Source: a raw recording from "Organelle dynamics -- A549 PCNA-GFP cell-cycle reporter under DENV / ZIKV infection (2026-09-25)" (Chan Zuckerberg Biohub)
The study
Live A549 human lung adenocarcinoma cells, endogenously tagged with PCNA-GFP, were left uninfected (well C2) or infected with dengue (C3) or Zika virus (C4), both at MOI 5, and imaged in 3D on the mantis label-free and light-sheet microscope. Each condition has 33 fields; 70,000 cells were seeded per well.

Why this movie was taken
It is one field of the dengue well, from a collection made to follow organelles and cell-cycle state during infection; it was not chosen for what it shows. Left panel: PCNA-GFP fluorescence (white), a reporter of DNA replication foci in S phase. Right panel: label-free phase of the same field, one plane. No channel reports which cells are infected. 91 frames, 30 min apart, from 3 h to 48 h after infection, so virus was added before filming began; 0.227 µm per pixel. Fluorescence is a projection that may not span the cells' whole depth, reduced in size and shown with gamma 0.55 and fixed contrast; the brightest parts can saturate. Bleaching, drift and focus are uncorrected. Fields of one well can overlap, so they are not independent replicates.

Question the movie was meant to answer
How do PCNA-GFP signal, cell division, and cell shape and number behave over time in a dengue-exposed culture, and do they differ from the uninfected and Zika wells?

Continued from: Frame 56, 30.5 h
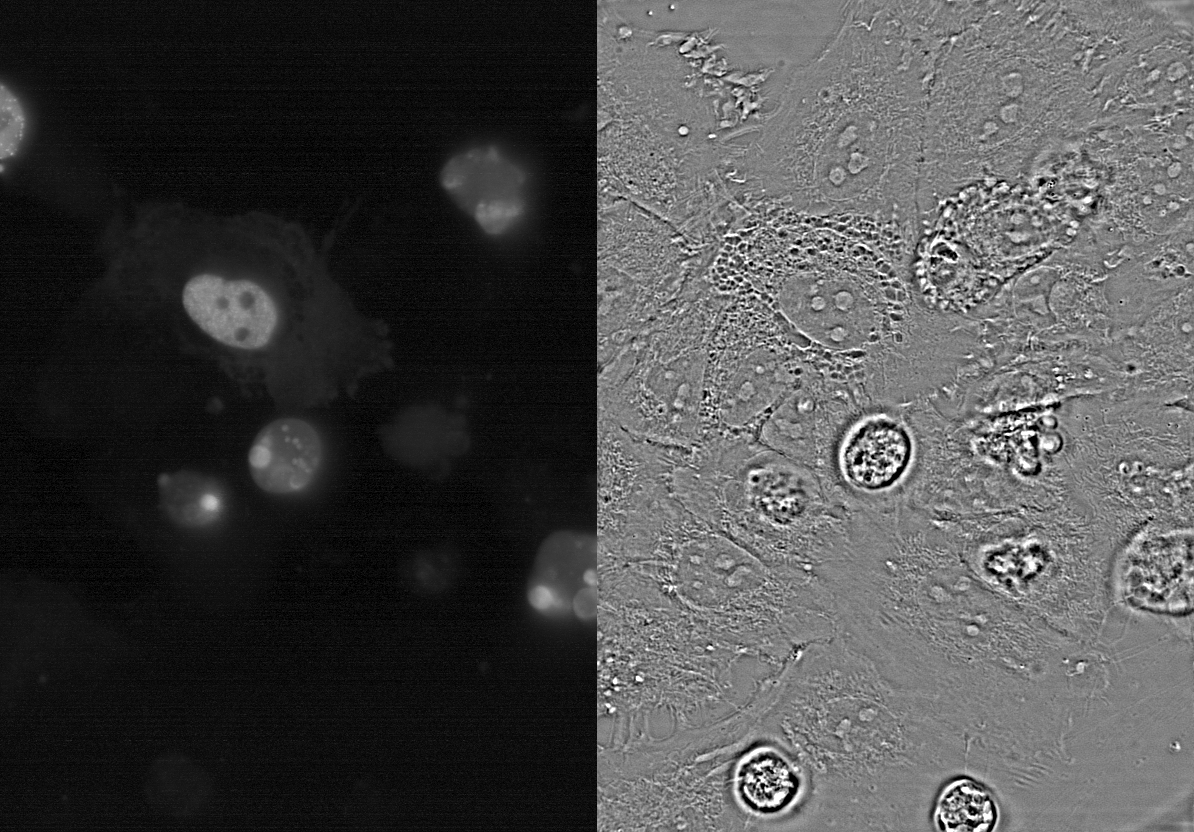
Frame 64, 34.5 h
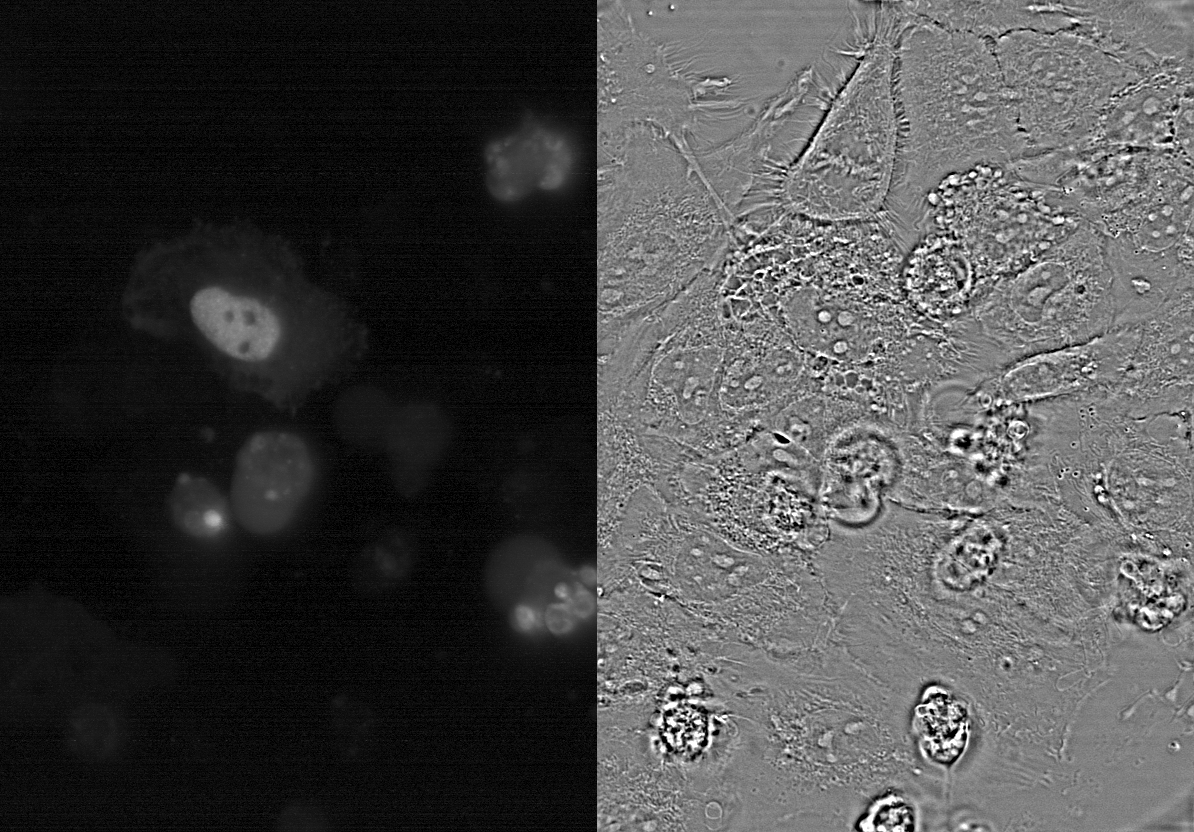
Cells in the upper sheet are still dividing, although much of the lower sheet is dying. A PCNA-dim cell above the survivor still had nucleoli at 33.0 h, rounded on dense retraction fibres with condensed chromatin at 33.5 h, and is two flat cells by 34.0 h, with several nucleoli re-forming in each by 34.5 h. The cell beside it lost its nucleoli behind a granular texture at 34.0 h, and at 34.5 h has pulled in on many fibres around two separate dense bands, which fits anaphase.

The surviving sister stays alive but strained, and her replication programme is no longer recognisable. Her nucleus is intact about 11.5 h after her first clear foci, with only a faint PCNA mottling that is still slightly coarser than in her G1 and no coarse rim foci like those of the earlier late-S cell. Replication may be slow, stalled or ending, but I cannot tell which. Her vacuoles merge or swell into larger compartments in an arc above the nucleus by 32.5 h, then look smaller and less regular at 34.5 h as her upper margin draws in.

Her dead sister swells and elongates. The large PCNA globule looks hollow at 32.0 h and is gone by 32.5 h, leaving PCNA more even, and a clear lobe bulges out by 34.0 h. Failing ion and volume control probably drives this, yet PCNA is still retained. The faint-PCNA corpse balloons similarly.

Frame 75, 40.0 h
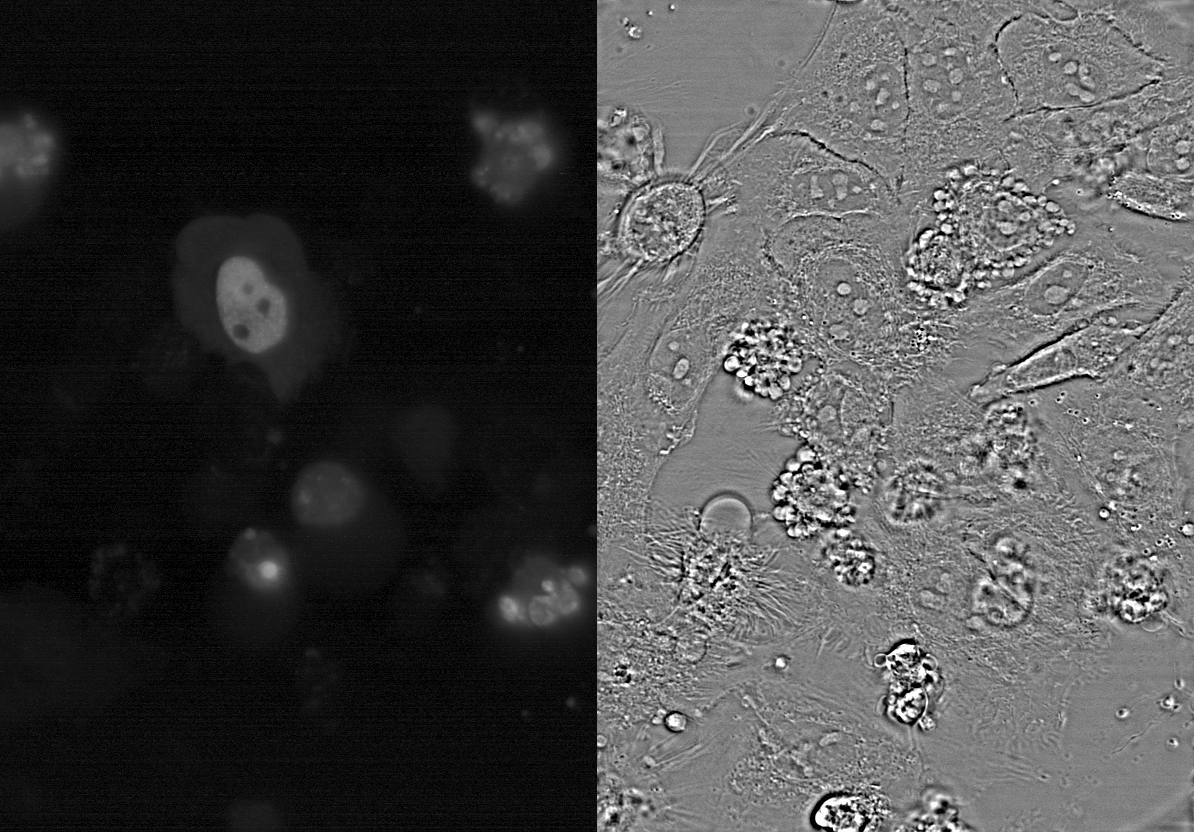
The surviving sister clears her vacuoles, so the vacuolation itself was reversible; whether it left lasting damage cannot be seen. Large compartments still arch over her nucleus at 37.0 h, shrink by 39.0 h and are gone by 40.0 h, while her cytoplasmic PCNA becomes more even and her margin smoother and more compact. Her nucleus remains intact, its last faint mottling fading nearly to the smoothness it had in G1. She has not divided 17 h after her first clear foci, so a late or prolonged G2 or a stalled S phase remains possible.

The neighbour caught on retraction fibres at 34.5 h has divided: two flat cells replace it by 35.0 h, each with several nucleoli by 35.5 h, and one lies directly above the survivor's vacuoles. A PCNA-dim edge cell has rounded smoothly on retraction fibres by 40.0 h, possibly another mitosis.

Death continues around them. A PCNA-dim cell at the opposite edge has collapsed into blebs by 36.0 h, and two more beside the survivor follow between 39.0 and 40.0 h, opening a gap in the sheet. Another, contracted on dense retraction fibres since 36.0 h, shows a clear balloon by 40.0 h; it has not reflattened, which separates it from the dividing cells. The dead sister separates into a compact PCNA remnant and a swollen balloon whose PCNA fades, probably through leakage.

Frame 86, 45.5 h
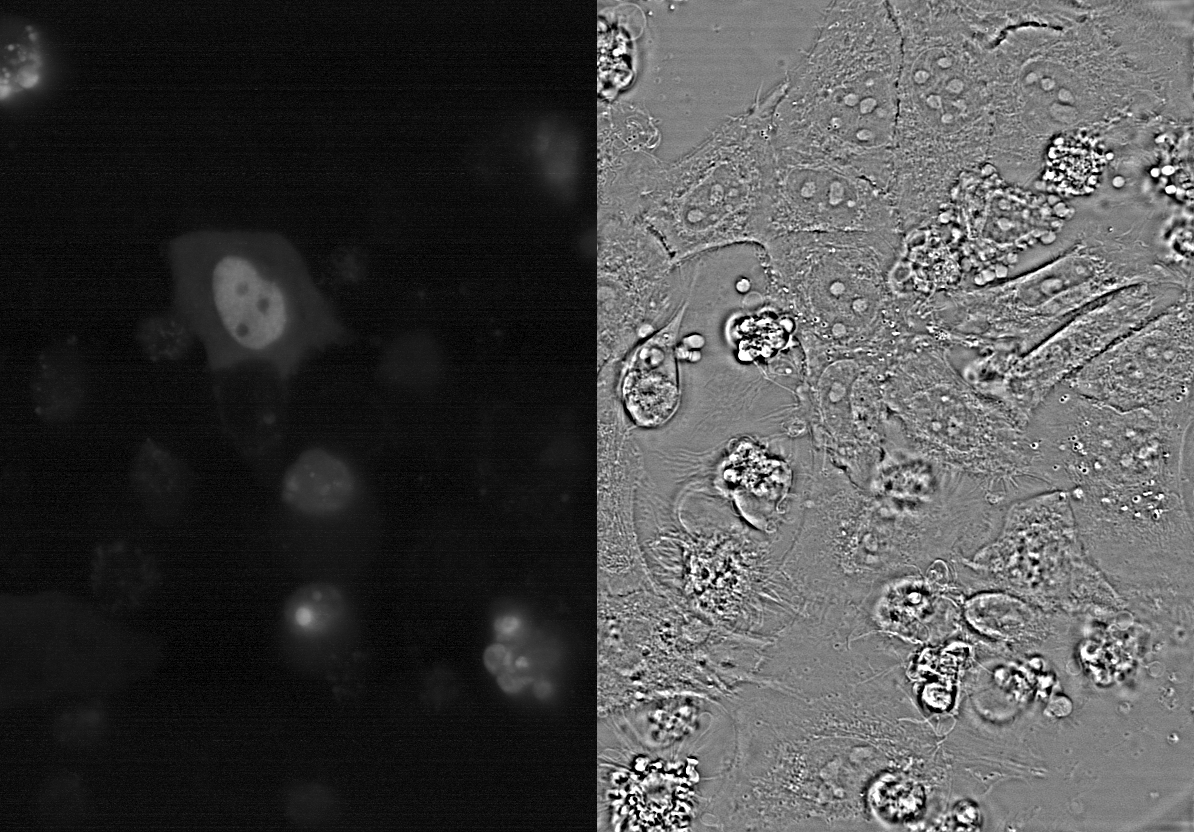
Death continues cell by cell in this dengue-exposed sheet, while other cells stay flat and intact. A PCNA-dim cell bordering the gap left of the survivor was still flat at 41.0 h and had collapsed into a blebbed cluster by 41.5 h. Its blebs spread apart by 43.5-44.5 h, and at 45.5 h a smooth teardrop with a clear compartment remains, probably as contractility fails and volume control is lost. The gap widens there. At the right of the upper sheet, a long cell with an intact nucleus at 44.0 h collapses into blebs by 44.5 h, so death is reaching that area too.

The cell rounded at 40.0 h has probably completed mitosis: by 40.5 h two cells abut in its place, and the fully visible one spreads and rebuilds nucleoli by 41.0-41.5 h, though its partner is cropped by the field's edge. PCNA-bright blebbed bodies come and go within an hour, so they are loose corpses, and a count of dead bodies would misstate local deaths.

The surviving sister keeps a smooth nucleus and an even, vacuole-free cytoplasm, while her margin respreads into angular corners. She remains undivided about 22.5 h after her first clear foci. In one uninfected field, four tagged daughters kept foci for about 15 h and entered mitosis 17.5-19 h after foci first appeared, so her cycle is overdue, which favours arrest in G2 or stalled S.

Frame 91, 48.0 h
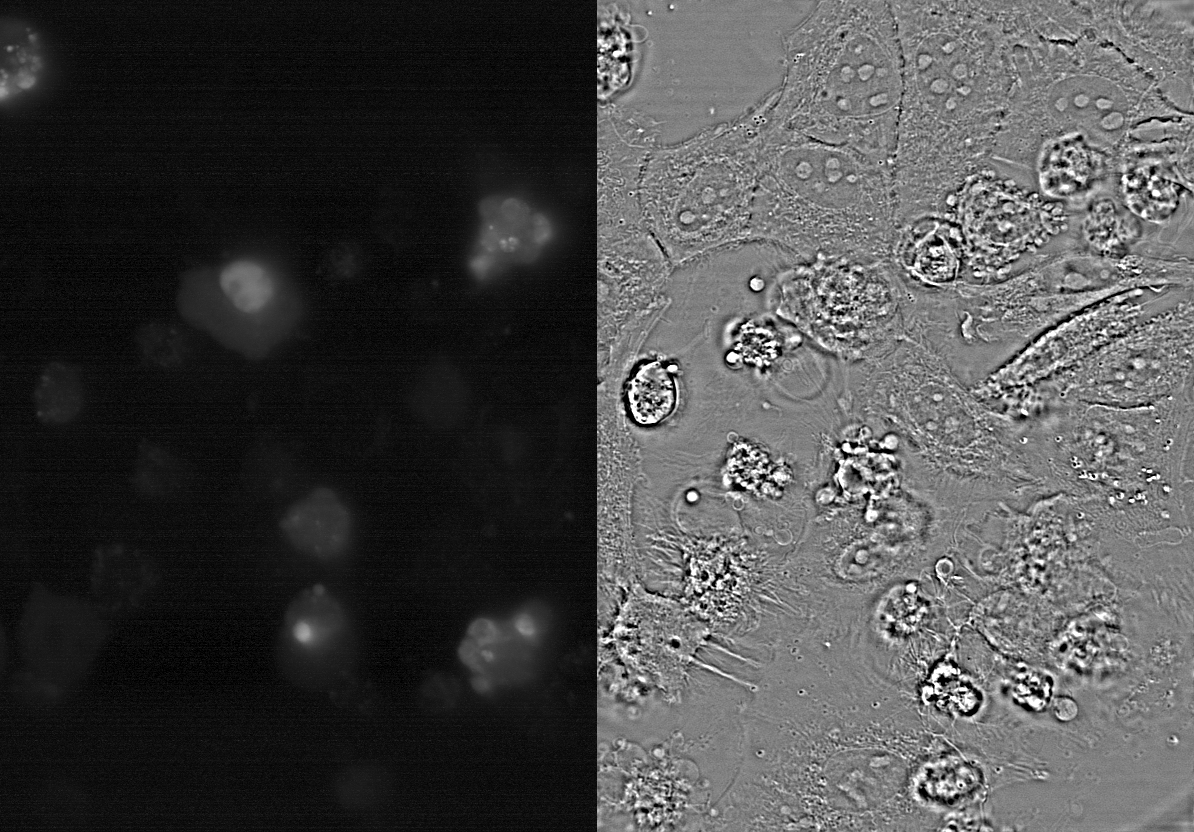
The surviving sister has now died in a way that fits apoptosis, about 25 h after her first clear replication foci and without dividing. She was flat at 46.0 h; by 46.5 h her margin had torn inward into blebs and fibres and her nucleus had lost about 40% of its projected area. PCNA stayed concentrated in that nucleus, which argues against mitosis. By 48.0 h her outline is smoother and her nucleus smaller and less sharply defined, but it has not broken into pieces as her sister's did, so chromatin collapse is slower or incomplete. Her vacuoles had cleared hours earlier, so they were not the immediate trigger, but lasting damage from that episode cannot be excluded.

The PCNA-dim cell below her contracts from 46.5 h and is a blebbed cluster by 48.0 h, while a faint-PCNA cell at the field's edge pulls in on long retraction fibres by 47.5 h. Loss of a neighbour's attachment or a shared stress could link these collapses. Cells in the upper sheet, several of them daughters of the divisions near 34 h, remain flat with intact nucleoli, so death is still selective. Three uninfected fields at this age form a nearly continuous sheet with only isolated dead cells, so the imaging light alone is an unlikely cause of so much death, though no marker ties any one death to dengue.

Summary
PCNA clamps polymerase to DNA, so its foci mark S phase, while diffuse nuclear PCNA fits G1 or G2. These sparse A549 cells first spread and proliferated. A PCNA-positive cell divided at 4.0-4.5 h, PCNA-dim neighbours divided repeatedly to about 24 h, and the gaps largely closed by 15 h. Another cell showed S-phase foci at 10.0 h and G2-like smooth PCNA by 16.0 h.

Death then came in scattered collapses that fit apoptosis. The granular cell died by 17.0 h and the G2 cell by 18.0 h; PCNA-dim cells followed from about 24 h. The lower daughter, whose nuclear envelope probably ruptured briefly at 16.0-16.5 h, collapsed at 26.5 h without visible S phase. Her sister began replicating at 22.5-23.0 h, lost clear foci by 29 h, was vacuolated from 29 h until nearly 40 h, and collapsed at 46.5 h undivided. Corpses blebbed, then rounded or ballooned, and some lost PCNA, probably through membrane rupture. Division went on alongside: two upper cells divided at 33.5-35.0 h. By 48.0 h corpses and gaps fill the lower sheet, while upper cells, several of them those daughters, remain flat with intact nucleoli.

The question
The movie answers the question partly. In this dengue-exposed field, PCNA foci formed and progressed, so DNA replication was not blocked outright. Division was most frequent before 24 h but did not stop: resolved divisions followed at 33.5-35.0 h and a probable one at 40.0-40.5 h. Cells shifted from flat and spreading (15.0 h) to increasingly blebbed, rounded or detached (30.5, 48.0 h). Attached cells evidently rose and then fell, although migration and drifting corpses prevent an exact count.

Three uninfected fields instead became nearly continuous sheets by 48 h with only isolated dead cells, still dividing, while a second dengue field and one Zika field also filled with blebbed and rounded corpses after about 30 h. Widespread death therefore goes with virus exposure in these fields and is unlikely to come from imaging light alone. The cell cycle may differ too: in one uninfected field four tagged daughters entered S 4.5-6 h after birth and kept foci for about 15 h, whereas the two sisters here spent 18 h or more without foci. This compares one well per condition and few tagged cells, with no infection marker, so it cannot attribute any single delay or death to dengue or separate dengue from Zika. PCNA intensity over time is unreliable because bleaching and focus are uncorrected.

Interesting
1. The upper daughter's vacuoles excluded cytoplasmic PCNA and cleared about 6 h before she died; the replicating edge cell's similar honeycomb faded within about 2 h. They could be swollen ER or endosomes in a temporary stress response; dengue does trigger an unfolded protein response in A549 cells [PMC2045667]. I am confident they formed and cleared, but not of their origin or any link to death. Live ER and endosome markers with dengue NS3 or dsRNA staining would test this, in infected and uninfected cells.

2. Her foci stayed clear for only about 6 h, faded to faint mottling without an obvious late-S rim pattern, and she had not divided when she collapsed 23.5 h after they appeared; uninfected daughters reached mitosis 17.5-19 h after S began. This could mean a stalled S phase or G2 arrest. The lack of division is clear; the stage is uncertain. EdU pulses, DNA content, γH2AX and cyclin B1 would separate these.

3. Sisters sharing a mother and neighbourhood died 20 h apart, and other cells survived and divided. The one that died first had leaked PCNA from her nucleus about 10 h earlier. Envelope rupture, unequal viral load or inherited stress tolerance could explain the divergence, which is certain; its cause is a guess. A live dengue reporter with caspase-3/7 dye, an NLS-tagged rupture reporter and lineage tracking, repeated under reduced light, would test it.

